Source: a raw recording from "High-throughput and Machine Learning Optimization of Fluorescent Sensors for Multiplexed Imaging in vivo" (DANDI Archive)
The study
The project optimizes genetically encoded calcium indicators and asks how well they report neuronal activity in vivo. Neurons in primary visual cortex of living mice express one green or red sensor. Several fields and depths per mouse were filmed by two-photon microscopy, during spontaneous activity (green sensors) or drifting gratings (red sensors).

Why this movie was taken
It is one of many recordings in that collection, not chosen for its content. Mouse C01 (labelled "Control", 90 days old, sex unknown), imaging site 2, field 2, 130 µm deep; neurons express jRGECO1a, a red sensor that brightens as calcium rises with firing. Excitation 1100 nm; the file identifier reads day 28, 10X objective, 4x zoom, 60 mW. Left panel: fluorescence in gray. Right panel: dF/F of the same field against each pixel's 25th percentile in this clip, lightly smoothed, black -8.6% to white +93.8%; fine flickering grain is noise. The clip is an excerpt (raw frames 6403-8202 of 9640), 12 raw frames averaged per frame, so 0.4 s apart, 0 to 59.6 s. Brief events are blurred. No motion or bleaching correction. Grating times and directions are not in the file; scale not recorded; orientation may be rotated or mirrored.

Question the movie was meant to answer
Does jRGECO1a fluorescence change in this field during the visual stimulation session, and if so where, when and by how much?

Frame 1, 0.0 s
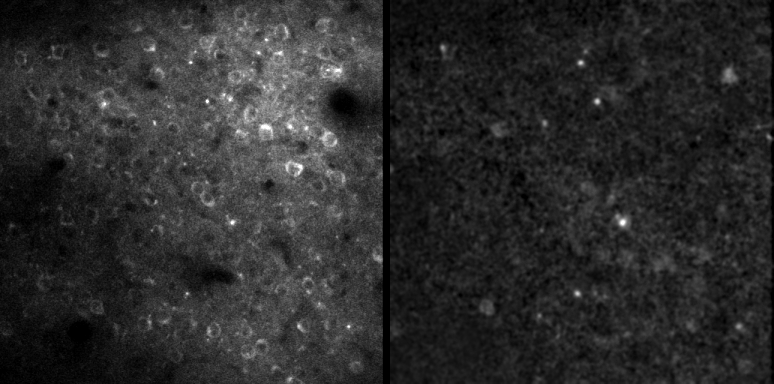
These are neurons of mouse primary visual cortex, 130 µm down, probably upper layer 2/3. Many cell bodies appear as rings because jRGECO1a fills the cytoplasm and is largely kept out of the nucleus; sensor in fine dendrites and axons makes the hazy neuropil between them, and the dark round or elongated gaps are probably blood vessels, which lack sensor. When a neuron fires, voltage-gated channels admit calcium; calcium binds the sensor's calmodulin, which closes on its partner peptide and brightens the red fluorophore, then pumps and buffers restore rest over a fraction of a second or longer. In visual cortex many neurons prefer particular grating directions, so the session probes which cells respond, though stimulus times are unknown here.

At this moment the population is mostly quiet: dF/F is near baseline across the neuropil and most somata. A few cell bodies are modestly raised, including a soma-sized patch at left of centre in the close-up, consistent with recent or ongoing firing in sparse, scattered neurons. The strongest signals are compact puncta, much smaller than somata, several matching bright spots in raw fluorescence. They may be active dendrites or axons crossing the plane, but mApple-based sensors also accumulate in lysosomes, and small tissue motion would make such bright spots mimic calcium rises. Their timing should help distinguish these.

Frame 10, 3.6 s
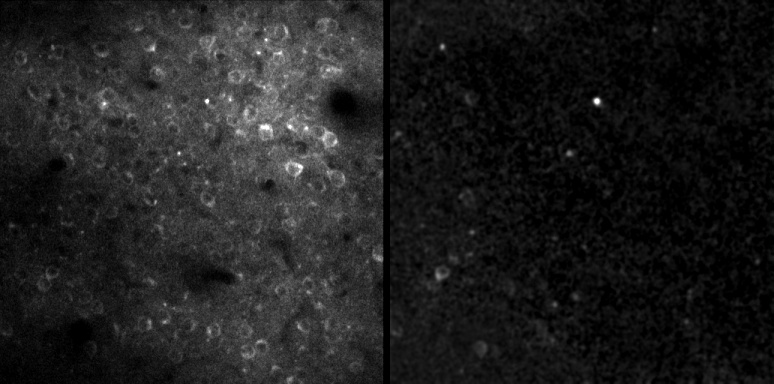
Firing stays sparse and moves from cell to cell rather than recruiting the population together. The clearest event is one neuron left of the field centre: its faint cytoplasmic ring brightens strongly at 2.4 s and is back near baseline by 3.2 s. That fits a short spike burst admitting calcium, followed by rapid clearance. Near the right edge, a compact site beside a cell peaks at 1.6 s and fades by 2.4 s, perhaps a neurite. By 3.6 s a lower-left soma is modestly raised.

The central punctum of the first frame is gone by 0.8 s. Such brevity fits a neurite transient better than a fixed lysosomal deposit, and neighbouring somata hold their positions, though a small axial shift remains possible. The upper punctum stays bright, dips at 2.4 s and returns, so its cause is unresolved.

Neuropil dF/F also falls slightly, mostly on the right. Local axonal and dendritic input may be weakening, but focal drift or bleaching could do the same.

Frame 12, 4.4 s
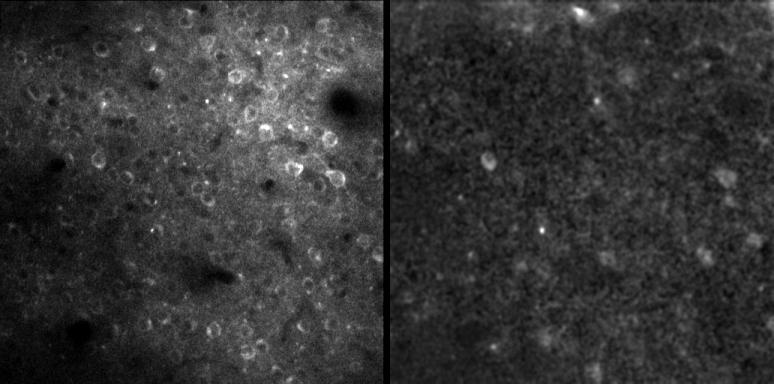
The network moves from sparse firing to more widespread activity, as a shared drive would produce. Neuropil dF/F climbs from about -4% at 3.6 s to 0% at 4.0 s and 9% at 4.4 s, while one soma left of centre, a neuron at the upper edge (the strongest, over 70%) and several cells on the right brighten. Shared input would drive local axons and dendrites and bring some neurons to fire; a grating or a change in arousal could do that, but neither is recorded here.

Cell bodies and vessel gaps keep their positions through the rise, so sideways brain movement explains little of it. A narrow dim strip along the upper margin brightens more than the rest, which hints at slight movement there, and a small change in depth is harder to exclude.

The upper punctum dims by about a third at 4.4 s while the neuropil around it rises, so it does not simply follow local input. A punctum beside a cell left of centre appears at 4.0 s and persists, perhaps an active neurite.

The neuropil's recovery argues against bleaching as the cause of its earlier fall.

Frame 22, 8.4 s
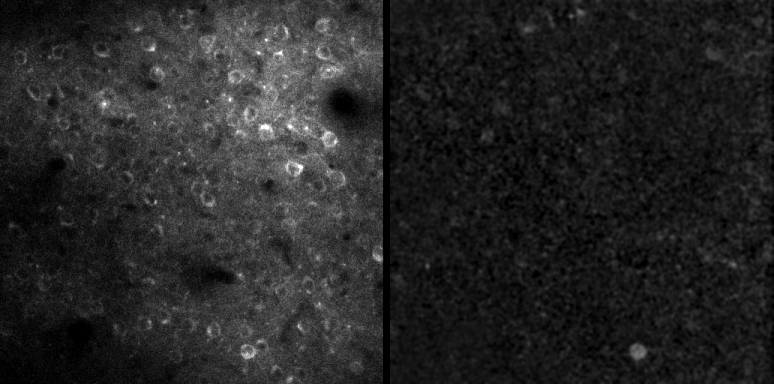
The population response builds to about 5.2–5.6 s, with neuropil near 12%, then subsides in steps, leaving sparse firing against quiet neuropil by 8.4 s. Two upper neurons brighten together at 5.2 s and fade by 6.4 s, which suggests common input; they then recover separately, the left one at 6.8 s and the right one at 7.2 s, so each also follows its own drive. Since they hold their positions and other somata join and drop out at different moments, calcium transients explain this better than movement.

At 6.8 s the upper-right neuron reaches about 66%, and a faint neuron near the centre lights up together with fine branches spreading from its soma. Calcium has probably entered its dendrites with back-propagating spikes.

At 7.6 s other thin branched processes near the upper-right edge light up along their length, in raw fluorescence too, and are only faint at 8.0 s. These are probably dendrites of one neuron, filled by back-propagating spikes or a dendritic spike; no parent soma is identifiable.

One lower neuron, faint since 7.2 s, is the brightest by 8.4 s, while falling neuropil suggests reduced local input.

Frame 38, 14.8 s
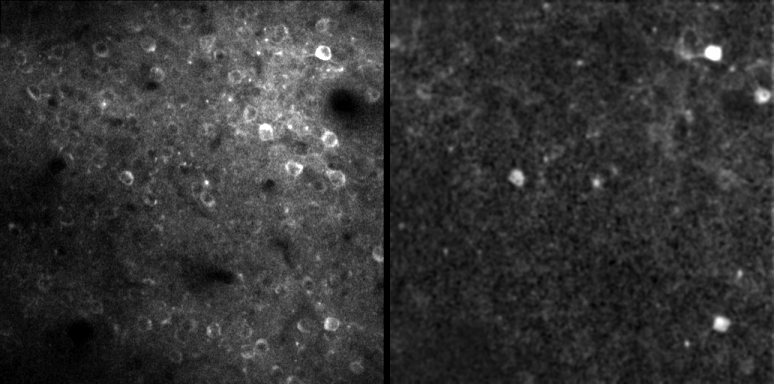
Firing stays sparse but now includes strong bursts in individual neurons. The upper-right neuron saturates the dF/F display at 9.6 s (about 94% or more), drops to a modest level by 10.4 s, nears baseline by 11.2 s and saturates again at 14.8 s. Both times a thin process joined to its soma lights up, so calcium probably rises in a dendrite too as spikes spread back into it. The neuron holds its position, which argues for firing rather than movement.

Other groups take turns. An upper-edge neuron peaks at 10.0 s (about 77%) with several weaker upper cells and a modest neuropil rise; at 10.4 s these are already fading while cells on the left come up and neuropil falls back. At 13.6 s one neuron on the right brightens along with aligned puncta beside it, perhaps swellings on a neurite.

By 14.8 s four somata are bright: the upper-right neuron, one at the right edge whose cytoplasm shows as a ring, a lower-right cell, and the left-of-centre neuron that fired at 2.4 s. Neuropil has risen too, particularly in the upper right, which fits stronger shared input, possibly a grating or arousal.

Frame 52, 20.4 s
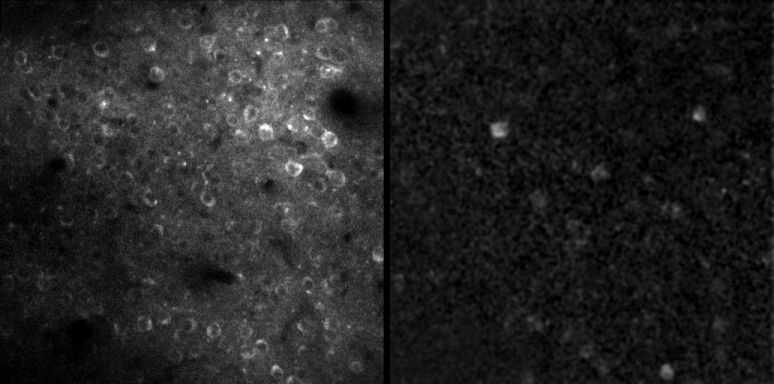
Shared activity peaks at 16.0–16.8 s, then gives way to sparse firing. Neuropil reaches about 14% across much of the field as the set of active neurons changes: the upper-right cell falls from saturation at 15.6 s to a modest level at 16.8 s while its neighbour just below brightens, and a central neuron saturates from 16.0 s. That fits common input recruiting different cells in sequence, possibly to a grating.

Neuropil has dropped to about 3% by 17.6 s, yet the central soma fades only over the next few seconds, with small rebounds. The lower-right neuron stays near saturation from 14.8 s to 18.8 s. In mouse visual cortex jRGECO1a falls by half in about 0.4 s after a stimulus ends [PMC4846379], so four seconds near the ceiling needs continued spiking, not slow clearance.

At 19.6 s a left-hand neuron lights up along with fine branches radiating from its soma. Calcium has probably spread through its dendrites with back-propagating spikes, though local dendritic spikes are possible. By 20.4 s the branches are gone while the soma remains raised; thin processes generally clear calcium faster because of their high surface-to-volume ratio. With surrounding anatomy in place, firing explains this better than movement.

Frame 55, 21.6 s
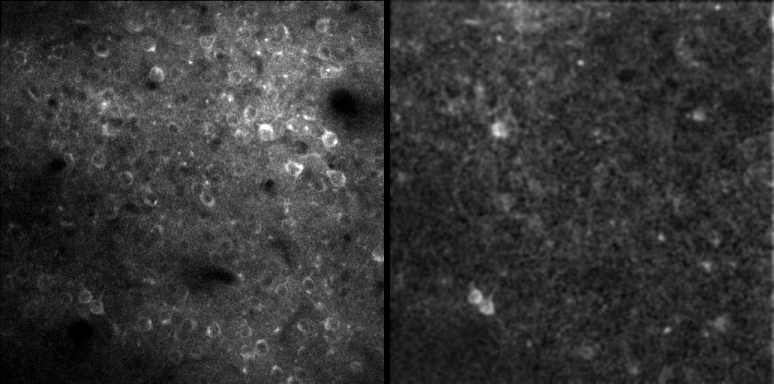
Firing passes rapidly between individual neurons, and at the end input appears to spread more widely. A lower neuron, faint at 20.4 s, bursts at 20.8 s (about 67%), dims at 21.2 s and is nearly at baseline by 21.6 s. A right-hand neuron peaks at 21.2 s, then falls. The left-hand soma instead climbs step by step, from about 41% at 20.4 s to 63% at 21.6 s, so renewed spiking must be adding calcium; slow clearance alone would have made it fade.

At 21.6 s two touching neurons at lower left light up together, their rings newly bright in raw fluorescence while neighbouring rings and the vessel beside them stay put. Shared input or similar tuning could fire both.

Neuropil dF/F rises at 20.8 s, eases at 21.2 s and is highest at 21.6 s, about 10% across the field and 14% near the upper edge, which fits many axons and dendrites becoming active. Streaks along the upper edge and a bright strip at the right edge point to slight movement, so the extra rise at that margin should not be read as calcium.

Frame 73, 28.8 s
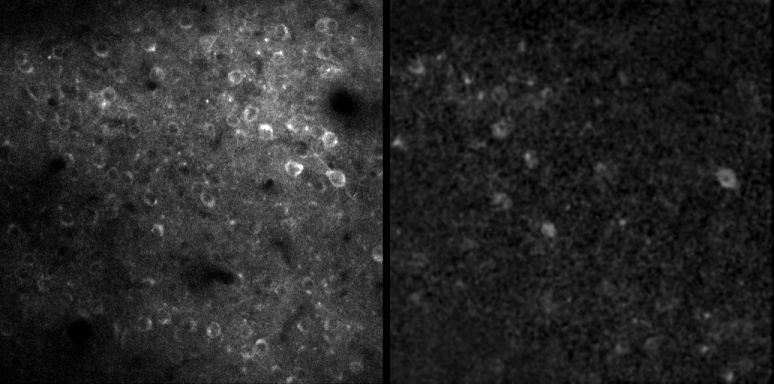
Input to the network seems to wax and wane while individual neurons fire in turn. Neuropil is quiet at 22.8 s, stronger at 24.8–26.0 s (about 9%), quieter at 26.4 s, strong again at 27.6 s but twice as strong on the left as on the right, and low by 28.8 s; so local a rise fits patchy axonal and dendritic activity better than whole-field movement. The left-hand soma peaks at 22.0 s and is almost at baseline by 22.8 s, supporting renewed spiking, not slow clearance, as the reason it stayed bright earlier.

At 25.2 s a chain of puncta lights up near the centre and is gone by 26.4 s, probably swellings on one active neurite. The strongest burst is an upper-left neuron that, after a smaller rise at 24.8 s, saturates from 26.0 s, remains bright at 27.6 s, rebounds briefly at 28.4 s and is faint by 28.8 s. A plateau lasting over a second implies sustained spiking. More neurites beside it brighten as it declines, so they may belong to other cells.

By 28.8 s a right-hand neuron begins to glow as a ring, as expected for cytoplasmic sensor.

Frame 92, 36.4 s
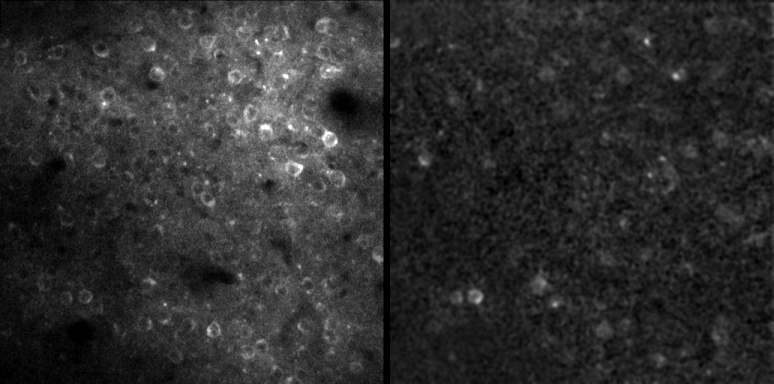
One intense burst opens a rotation of individual neurons. At 29.2 s the right-hand neuron, only a modest ring at 28.8 s, saturates together with several branches radiating from its soma; by 29.6 s the branches have almost gone and the soma is about half as bright. Calcium has probably swept through its dendrites with back-propagating spikes and cleared faster from the thin branches. Neuropil is at a low at 29.6 s, so this burst needs no broad shared input.

Neuropil climbs at 30.0–30.8 s, when a small lower-right cell lights up with a thin process leading from it. An upper-left neuron peaks at 30.4 s, dips, and is strong again at 31.2 s, as renewed spiking would do, with puncta beside it that may be its dendrites or passing axons.

The network is nearly silent at 32.8 s. A left-hand neuron fires at 33.2 s and is close to baseline 0.4 s later, and an upper-right neuron follows at 34.0 s. Shared activity returns at 34.4–34.8 s and 36.0 s, recruiting a scattered left-hand group that includes a lower-left pair, still raised at 36.4 s. Its right-hand member is one of the two cells active at 21.6 s; its partner then was a different, touching neighbour.

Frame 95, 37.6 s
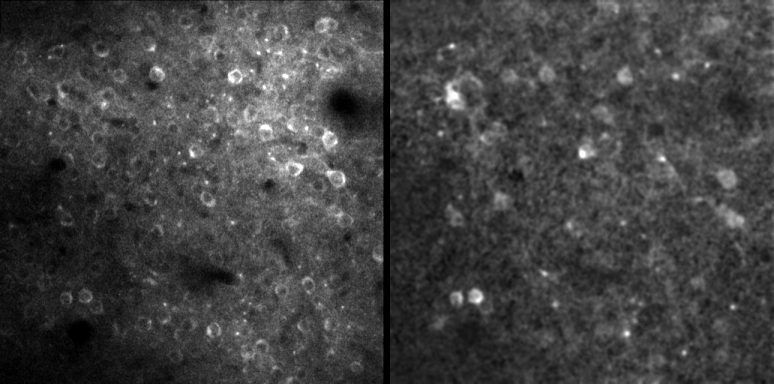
The network drops almost silent, then is recruited broadly within less than a second, as expected if many neurons receive a shared drive from a grating or a change in arousal. At 36.8 s somata and neuropil are all near baseline; neuropil dF/F is about 13% by 37.2 s and 17% at 37.6 s, the highest so far. Joining it are an upper-left soma close to saturation, a central neuron (about 75%) that brightens unevenly around its cytoplasm, a row of upper neurons and two on the right.

The lower-left pair fades and then brightens together while holding position, so common input or similar tuning is likely. Fine processes on the right also light up, probably active neurites, and arc-like processes extend from the upper-left soma, probably its own dendrites or fibres beside it.

Vessel gaps and rings keep their places in raw fluorescence, so sideways movement adds little. Steadily bright somata with little activity of their own gain only about half as much light as the neuropil between them, which argues against a general change in illumination. In other mouse visual cortex recordings neuropil activity is coherent over at least 200 µm [PMC5519560]. A small shift in depth cannot be excluded.

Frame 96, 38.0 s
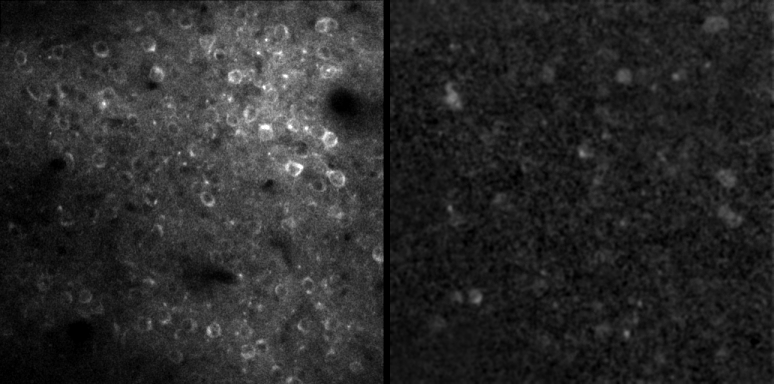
The shared recruitment collapses within 0.4 s. Neuropil dF/F falls from about 17% to 3% across the field, while the neurons that fired keep a weaker calcium signal in the same places: the upper-left soma, the central neuron, one of the upper row, the two on the right and the brighter member of the lower-left pair. Most have dropped to between a quarter and a half of their peak, and the thin right-hand processes have almost vanished, as expected if fine neurites clear calcium faster than cell bodies.

The speed is near the sensor's limit but not beyond it. jRGECO1a signals in mouse visual cortex fall by half in about 0.4 s on average [PMC4846379], and at 33.2 s one left-hand soma fell from about 63% to 16% in a single step while neuropil was quiet. A brief volley of shared input that stops abruptly could therefore explain the drop.

The arc beside the upper-left soma disappears while the soma stays raised, which fits thin dendrites or fibres losing calcium first. Rings and vessel gaps keep their positions in raw fluorescence, so nothing here requires tissue movement, although a small axial component cannot be ruled out.

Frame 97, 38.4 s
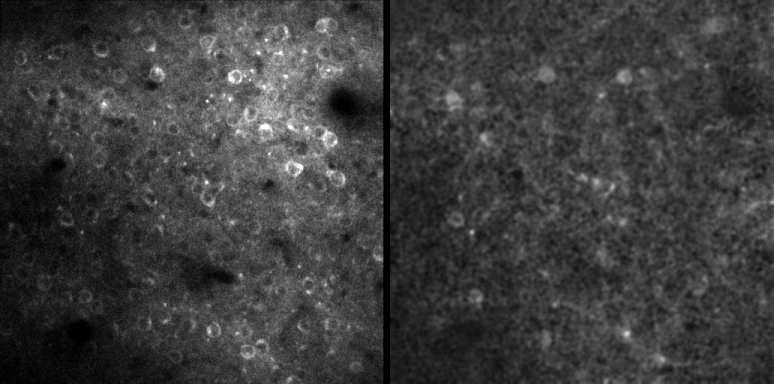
A second wave of shared activity arrives only 0.4 s after the first collapsed: neuropil dF/F returns to about 15% across the field. Rings and vessels stay where they were, and steadily bright somata again gain less light than the surrounding neuropil, so repeated volleys of common input to local axons and dendrites are more plausible than the tissue moving in and out of focus.

Fewer cell bodies join this time. The two upper-row neurons brighten again (about 39% and 46%), as do the upper-left soma and a cell left of centre, all of which were also active at 37.6 s. The two right-hand somata and the central neuron barely recover and are hard to see against the raised neuropil. The neuropil is nearly as bright as in the first wave while somatic firing is weaker, as would happen if many terminals and dendrites were active but few cells reached threshold.

Below the central neuron a short chain of puncta with an angled branch lights up, in raw fluorescence too. These are probably swellings along an active neurite, perhaps an axon or dendrite crossing the plane. Whether the chain outlasts the neuropil rise will help decide.

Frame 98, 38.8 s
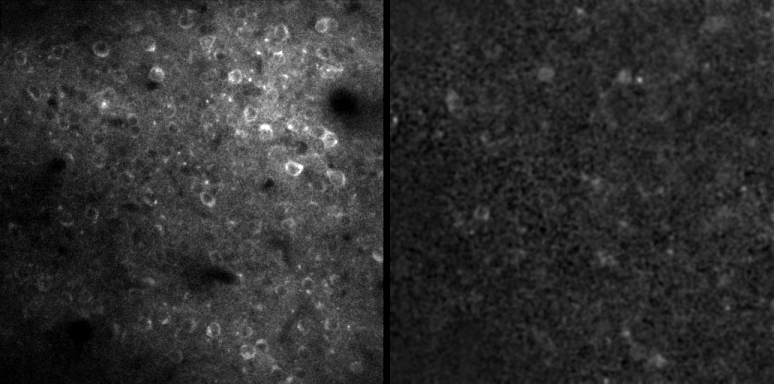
The second wave of shared activity subsides, more gradually than the first. Neuropil dF/F falls from about 15% to 6% in 0.4 s, a little over half, which is close to the roughly 0.4 s half-decay reported for jRGECO1a in mouse visual cortex [PMC4846379]. Calcium clearance after the input stops is enough to explain it.

The somata dim at a similar pace. The two upper-row neurons keep about 60% of their signal in the same places, the upper-left cell about half, and the soma left of centre somewhat less, as expected for residual calcium being removed after real firing.

The central chain shrinks to two faint puncta, still brighter than the neuropil around them, and its angled branch disappears. A thin neurite clearing calcium would look like this.

Both members of the lower-left pair have faded to near baseline, and their rings are still visible in place in raw fluorescence beside an unchanged vessel. Their joint rise and fall across the two waves favours common input or similar tuning over a change of focus, though the drive itself is not recorded.

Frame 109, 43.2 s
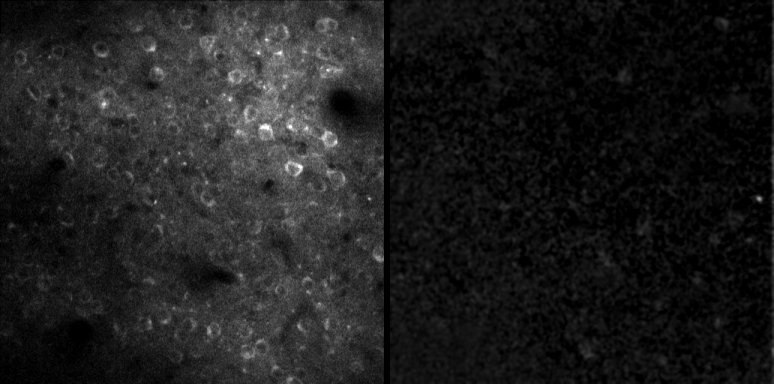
Firing passes between individual neurons, and then the local network falls almost silent. The left member of the upper-row pair brightens at 39.6 s, nearly returns to baseline at 40.4 s and brightens again at 40.8 s. A lower neuron, one of a touching pair, follows the same course and fires a third time at 41.6 s after dropping at 41.2 s. Both hold position, so separate spike bursts are likely, and their shared timing suggests common input.

The right member of the upper row saturates at 41.6 s, its whole soma bright in raw fluorescence too, alongside scattered neurons on the left. It is at about half that level 0.4 s later, modest by 42.4 s and a trace by 43.2 s, as expected when firing stops and calcium is cleared.

The central chain, including its angled branch, flares again in the same place at 39.6 s and one site does so weakly at 40.8 s, without a strong neuropil rise. A process that lights up repeatedly in one spot is best explained as an active neurite.

By 43.2 s neuropil is at its lowest so far and dark almost everywhere, suggesting weak local input. One compact site near the right edge stays bright, its cause unresolved.

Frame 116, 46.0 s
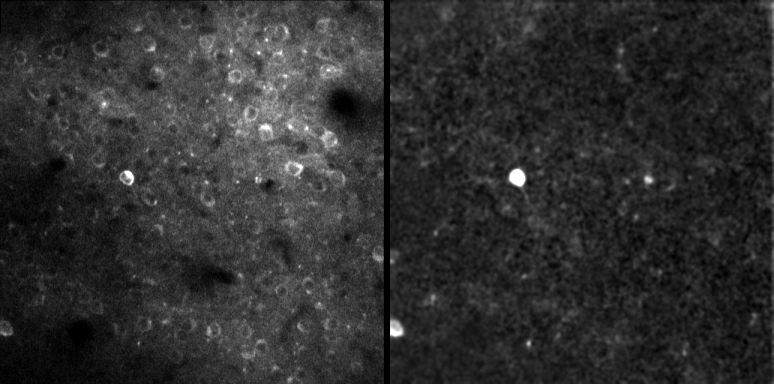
Near-silence gives way to intense firing in two neurons. Several scattered somata rise weakly at 43.6 s and mostly fade by 44.0 s; one left-hand neuron fires alone at 44.4 s (about 43%) and clears within 0.8 s, leaving the network almost at baseline at 45.2 s. Then the left-of-centre neuron that fired at 2.4 and 14.8 s is modestly raised at 45.6 s and saturates by 46.0 s, its cytoplasmic ring bright in raw fluorescence around a darker nucleus. A high-frequency burst, with calcium entering faster than it is cleared, would explain this climb. A thin process leading from the soma also lights up faintly, probably a dendrite invaded by back-propagating spikes.

A neuron at the lower-left edge brightens strongly too, which could reflect shared drive or coincidence. Neuropil rises from about -2% at 45.2 s to 5% at 46.0 s, in keeping with some shared input; a brighter band along the upper edge points to slight movement at that margin. Puncta right of centre strengthen from 45.6 s; their smeared look in raw fluorescence leaves neurite activity and motion both possible.

The compact right-edge site from 43.2 s is gone by 43.6 s, so it was transient.

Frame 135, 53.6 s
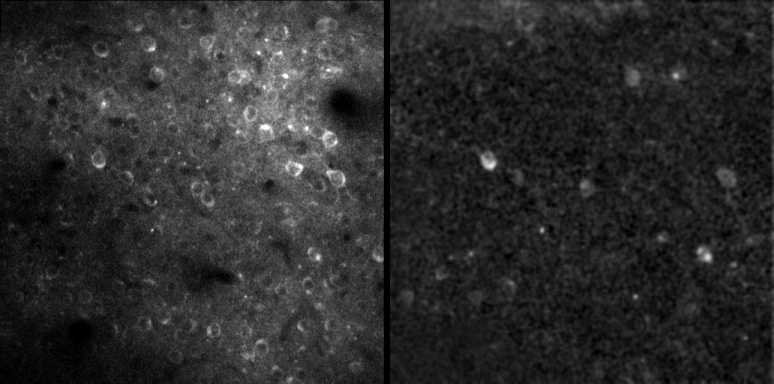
The left-of-centre neuron keeps firing in bursts, then the network falls quiet before a different set of cells takes over. Its soma dips to about 53% at 47.2 s, recovers at 47.6 s, dips to 41% at 48.0 s and is saturated again from 48.4 to 49.6 s with its thin process lit, before decaying to near baseline by 51.2 s. Dips and returns in one place require renewed spiking. The lower-left edge neuron is faint at 48.0–48.4 s but strong again at 48.8 s, so the two cells share much of their activity without matching burst for burst, as common input plus their own drive would produce.

A right-hand neuron beside the large vessel lights up with processes at both ends, peaking at 47.6 s. At 50.4 s another, higher neuron bursts with long branches radiating from its soma, probably dendrites flooded by back-propagating spikes; they are gone by 50.8 s.

Neuropil is raised at 46.8 and 48.8 s, then very dark at 50.8–52.4 s. An upper-edge soma is active from 51.6 to 52.8 s. At 53.2 s neuropil rises only in the upper right, a local input. By 53.6 s a left-hand neuron and a lower-right cell are active. Extra brightening along the upper edge may be movement.

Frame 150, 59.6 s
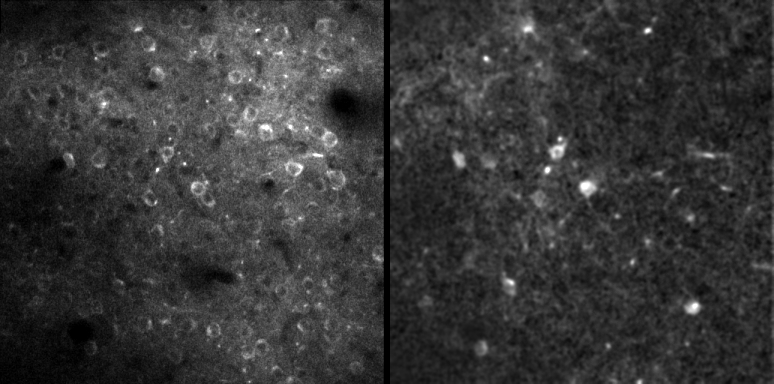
Shared input rises, the network quiets almost completely, then firing returns, strongest at the end. Neuropil climbs to about 10% at 54.4 s, more on the right than the left, while the left-hand burst of 53.6 s decays. A central punctum lights up at 55.6 s and becomes an aligned row by 56.8 s, probably swellings on one active neurite. Traces outlast the near-silence of 57.6 s, so it does not simply follow field-wide neuropil. A lower-left soma dims then and recovers at 58.4 s, as renewed spiking would do.

The central neuron fires weakly at 58.0 s, rebuilds through 59.2 s and saturates at 59.6 s on its pre-existing ring, with fine processes beside it, so firing is the best explanation. A neuron left of centre with flanking puncta, a soma beside the left-hand vessel and a lower-right cell are bright too. Neuropil climbs to about 10%, with thin fibres lit on the right and at upper left, consistent with shared drive and active neurites; rings and vessels stay in place, though a small change in depth cannot be excluded. Jointly, jRGECO1a reports sparse, changing firing here; without stimulus times, none can be tied to gratings.

